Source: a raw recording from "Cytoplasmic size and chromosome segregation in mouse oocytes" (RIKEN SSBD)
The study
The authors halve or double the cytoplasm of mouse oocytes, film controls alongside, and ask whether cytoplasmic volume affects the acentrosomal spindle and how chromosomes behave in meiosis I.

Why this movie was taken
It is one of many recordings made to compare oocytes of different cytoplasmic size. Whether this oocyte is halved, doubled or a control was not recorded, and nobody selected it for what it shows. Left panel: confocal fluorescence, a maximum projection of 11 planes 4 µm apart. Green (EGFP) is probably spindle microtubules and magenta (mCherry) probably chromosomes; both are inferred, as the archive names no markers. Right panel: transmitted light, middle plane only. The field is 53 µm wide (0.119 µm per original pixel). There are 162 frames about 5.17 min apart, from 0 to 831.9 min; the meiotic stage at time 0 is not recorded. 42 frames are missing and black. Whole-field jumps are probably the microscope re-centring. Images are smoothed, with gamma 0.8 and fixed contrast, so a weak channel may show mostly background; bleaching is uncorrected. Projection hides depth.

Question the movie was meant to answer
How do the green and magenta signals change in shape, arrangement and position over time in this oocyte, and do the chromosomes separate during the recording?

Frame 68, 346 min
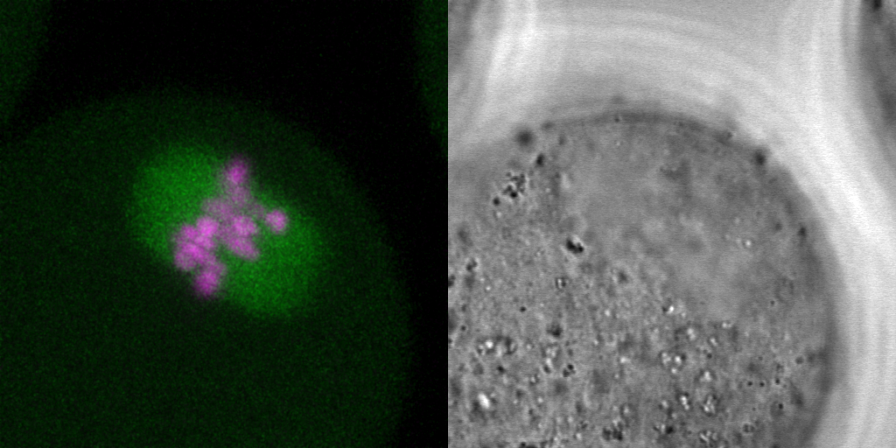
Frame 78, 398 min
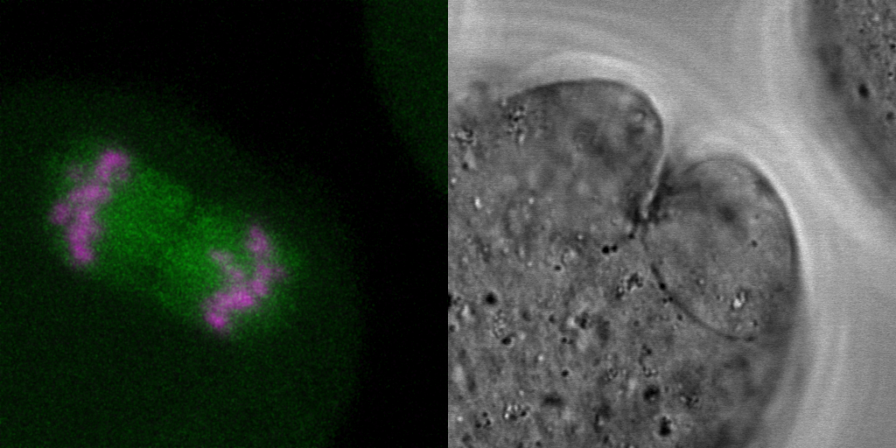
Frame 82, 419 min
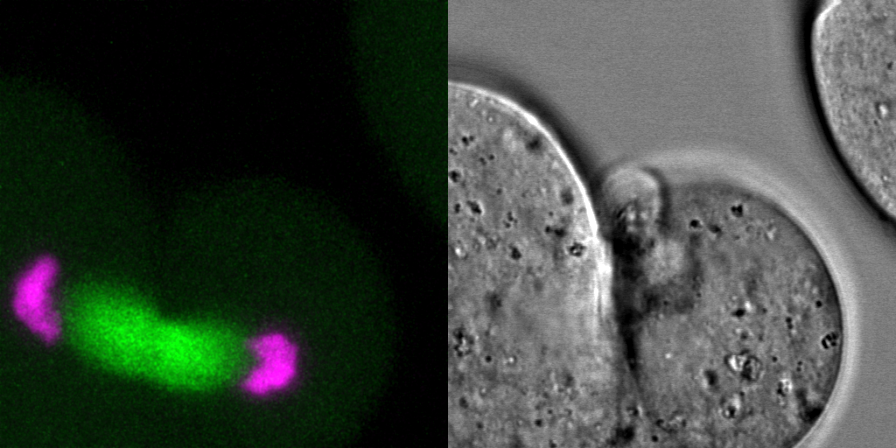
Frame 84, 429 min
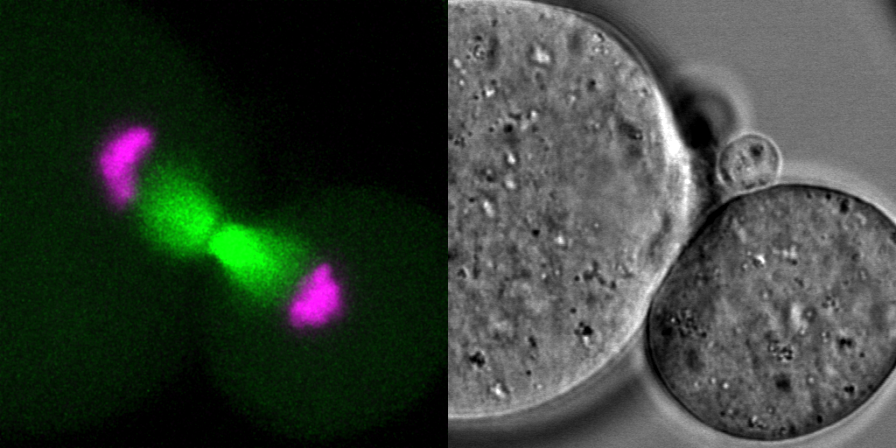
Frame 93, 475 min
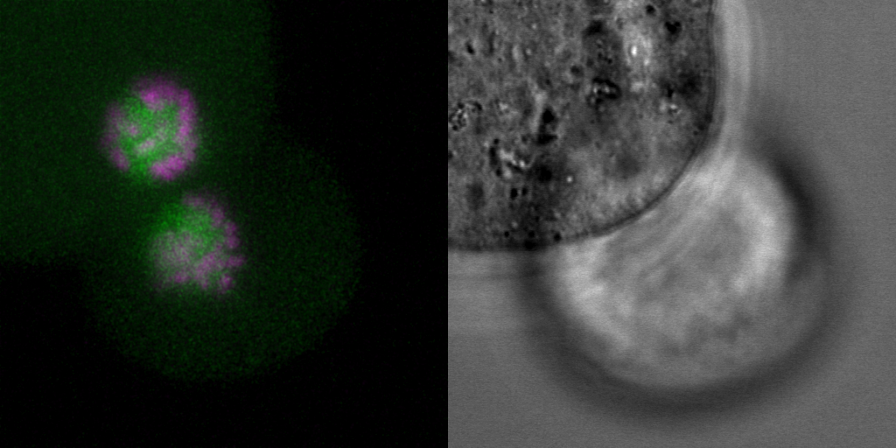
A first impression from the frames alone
Very large polar body after a spindle lying nearly parallel to the cortex divides. Seen: the spindle lies nearly parallel to the cortex before anaphase, the furrow starts from the near side, and the closed lobe is about 30 µm across, just over half the starting cell diameter. Known: spindles near the cortex that do not point at it can produce large polar bodies. Inference: a small cell may add a geometric cause, because an anaphase spindle over 30 µm long in a cell about 59 µm across places its midzone deep whichever way it points. No zona is obvious in transmitted light, so loss of confinement could also let the lobe swell and round up.

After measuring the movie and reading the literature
Biggish polar body from a sideways spindle
In one small mouse egg cell the division spindle lay sideways near the surface, the near side furrowed first, and a rounded cell of roughly 15% of the volume was cut off, a size only just counted as large and a sequence already published for ordinary mouse oocytes.

What could not be tested comes first. The claim that orientation caused the lobe size needs same-size oocytes with perpendicular spindles, a 3D angle, and furrow timing from anaphase onset. None was available: black frames hide onset, and the data are projections.

What is seen, in one oocyte, is as the first reader described. At frames 66-75 the spindle, about 23 um long, lies 80-90 degrees off the radius of a 57-59 um cell, its centre about 14 um below the nearest cortex. At frame 78 the chromosomes have parted and the near cortex is deeply notched, while the far side stays smooth through frame 80. By frames 84-87 a round lobe of 29-32 um remains, about 52% of the parent diameter and roughly 15% of its volume. Lobe plus oocyte sum to 85-98% of the parent, so projection is unlikely to have created the size, though moderate flattening is possible. Projection could well have distorted the angle and depth, since the blurred cell edge suggests the spindle is off the equator.

"Very large" is too strong. Published control polar bodies average 41-43% of oocyte diameter and above 50% counts as large.

The tilted-spindle explanation is kept at about 50%. Wei et al., the nearest paper opened, describe it in untreated oocytes: early near-side furrow, then near-equal or unequal cleavage depending on migration. Evidence against is substantial. Of three other movies, none repeats the sequence. Of two measurable lobes, one came from this sideways spindle and one, 26-31 um from a 60 um cell, from a central spindle. Sideways orientation is therefore not required.

The idea that a long spindle in a small cell places the midzone deep does not work as simple geometry. A flat cut at the metaphase midzone predicts 43-50% of the volume, about three times the outcome, in both oocytes. Spindle or furrow must have shifted, or depth misleads. An ordinary-sized polar body in a small cell is a live rival, about 30%, but rests on two lobes and no full-size control.

Swelling without a zona is weakly opposed: the lobe goes from 34-36 um to about 30 um at frames 84-87 and is 30 um at frame 93, but clipped frames 89-90 read 32-36 um. No movie clearly has a zona, so there is no contrast.

The source abstract mentions neither polar body size nor orientation; the paper was not available. The observation is real, the mechanism already known, and the new remainder is one case in a small oocyte.

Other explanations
1) Small cell with an ordinary-sized polar body, about 30% as main cause. For: published control ratios of 41-43% applied to a 70-75 um oocyte (established knowledge, not measured here) give about 28-32 um, the size seen; 2014_3_19_L20, about 60 um, also makes a 26-31 um lobe from a central spindle. Against: no full-size control with a measurable lobe, so no scaling test could be run; n = 2 lobes. 2) No zona, so the lobe swells or rounds up, about 10%. For: no zona is seen and cells lie directly together. Against: no clear later growth (30 um at frame 93), but frames 89-90 give 31.8-36.1 um and are clipped, so this is weak; all available oocytes look zona-free, so there is no contrast. The early fall from 34-36 to about 30 um could itself be rounding. 3) Projection or a flattened lobe exaggerating size, about 5%: volumes sum to 85-98% of the parent and two channels agree roughly. 4) Other causes such as altered signalling or handling, about 5%: not testable.

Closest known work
Nearest, opened: PMC6168559, Wei et al. 2018. Same: in untreated meiosis I oocytes, cortical non-perpendicular spindles furrow early and on the near side only; without migration/protrusion cleavage is near-symmetrical, with pole anchoring it is asymmetric; central spindles furrow on both sides and later migration reduces polar body size. Differs: oocyte size not altered; midzone closer to the cortex (7.1 um mean). Left as new: only that one such case occurs in a 58 um oocyte, ending at an intermediate size. Opened: PMC7341875, 2020. Same: one-sided deep furrow without protrusion gives large polar bodies; control PB width 41-43% of oocyte diameter, >50% large. Differs: Nampt depletion with long spindles. Opened: PMC12800424, size-altered embryos; nothing on polar body size in the passages read. Abstract only: PMC4074394 (DMSO, large polar bodies), PMC3256179 (cAMP, equal division). No paper on polar body size in halved oocytes was found.

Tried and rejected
Flat cut through the metaphase midzone as predictor of lobe volume: 0.43-0.50 at frames 66-75 here (0.30-0.32 at frames 57-60, before the final pose) and 0.42-0.50 in 2014_3_19_L20, against about 0.13-0.17 and 0.08-0.14; rejected as a quantitative account. Sideways orientation as a requirement: contradicted by the central spindle in 2014_3_19_L20. Swelling after closure: no clear increase, but frames 89-90 fits scatter upward. Regression over recordings: cannot be run with two lobes. Circle fits for 2014_3_19_L36 after frame 145 and for main frames 78-80 were poor and are not used. Green and transmitted-light fits disagree by 1-4 um for the lobe in 2014_3_19_L20 (26.3-29.2 against 30.9-31.1 um, frames 93-96).

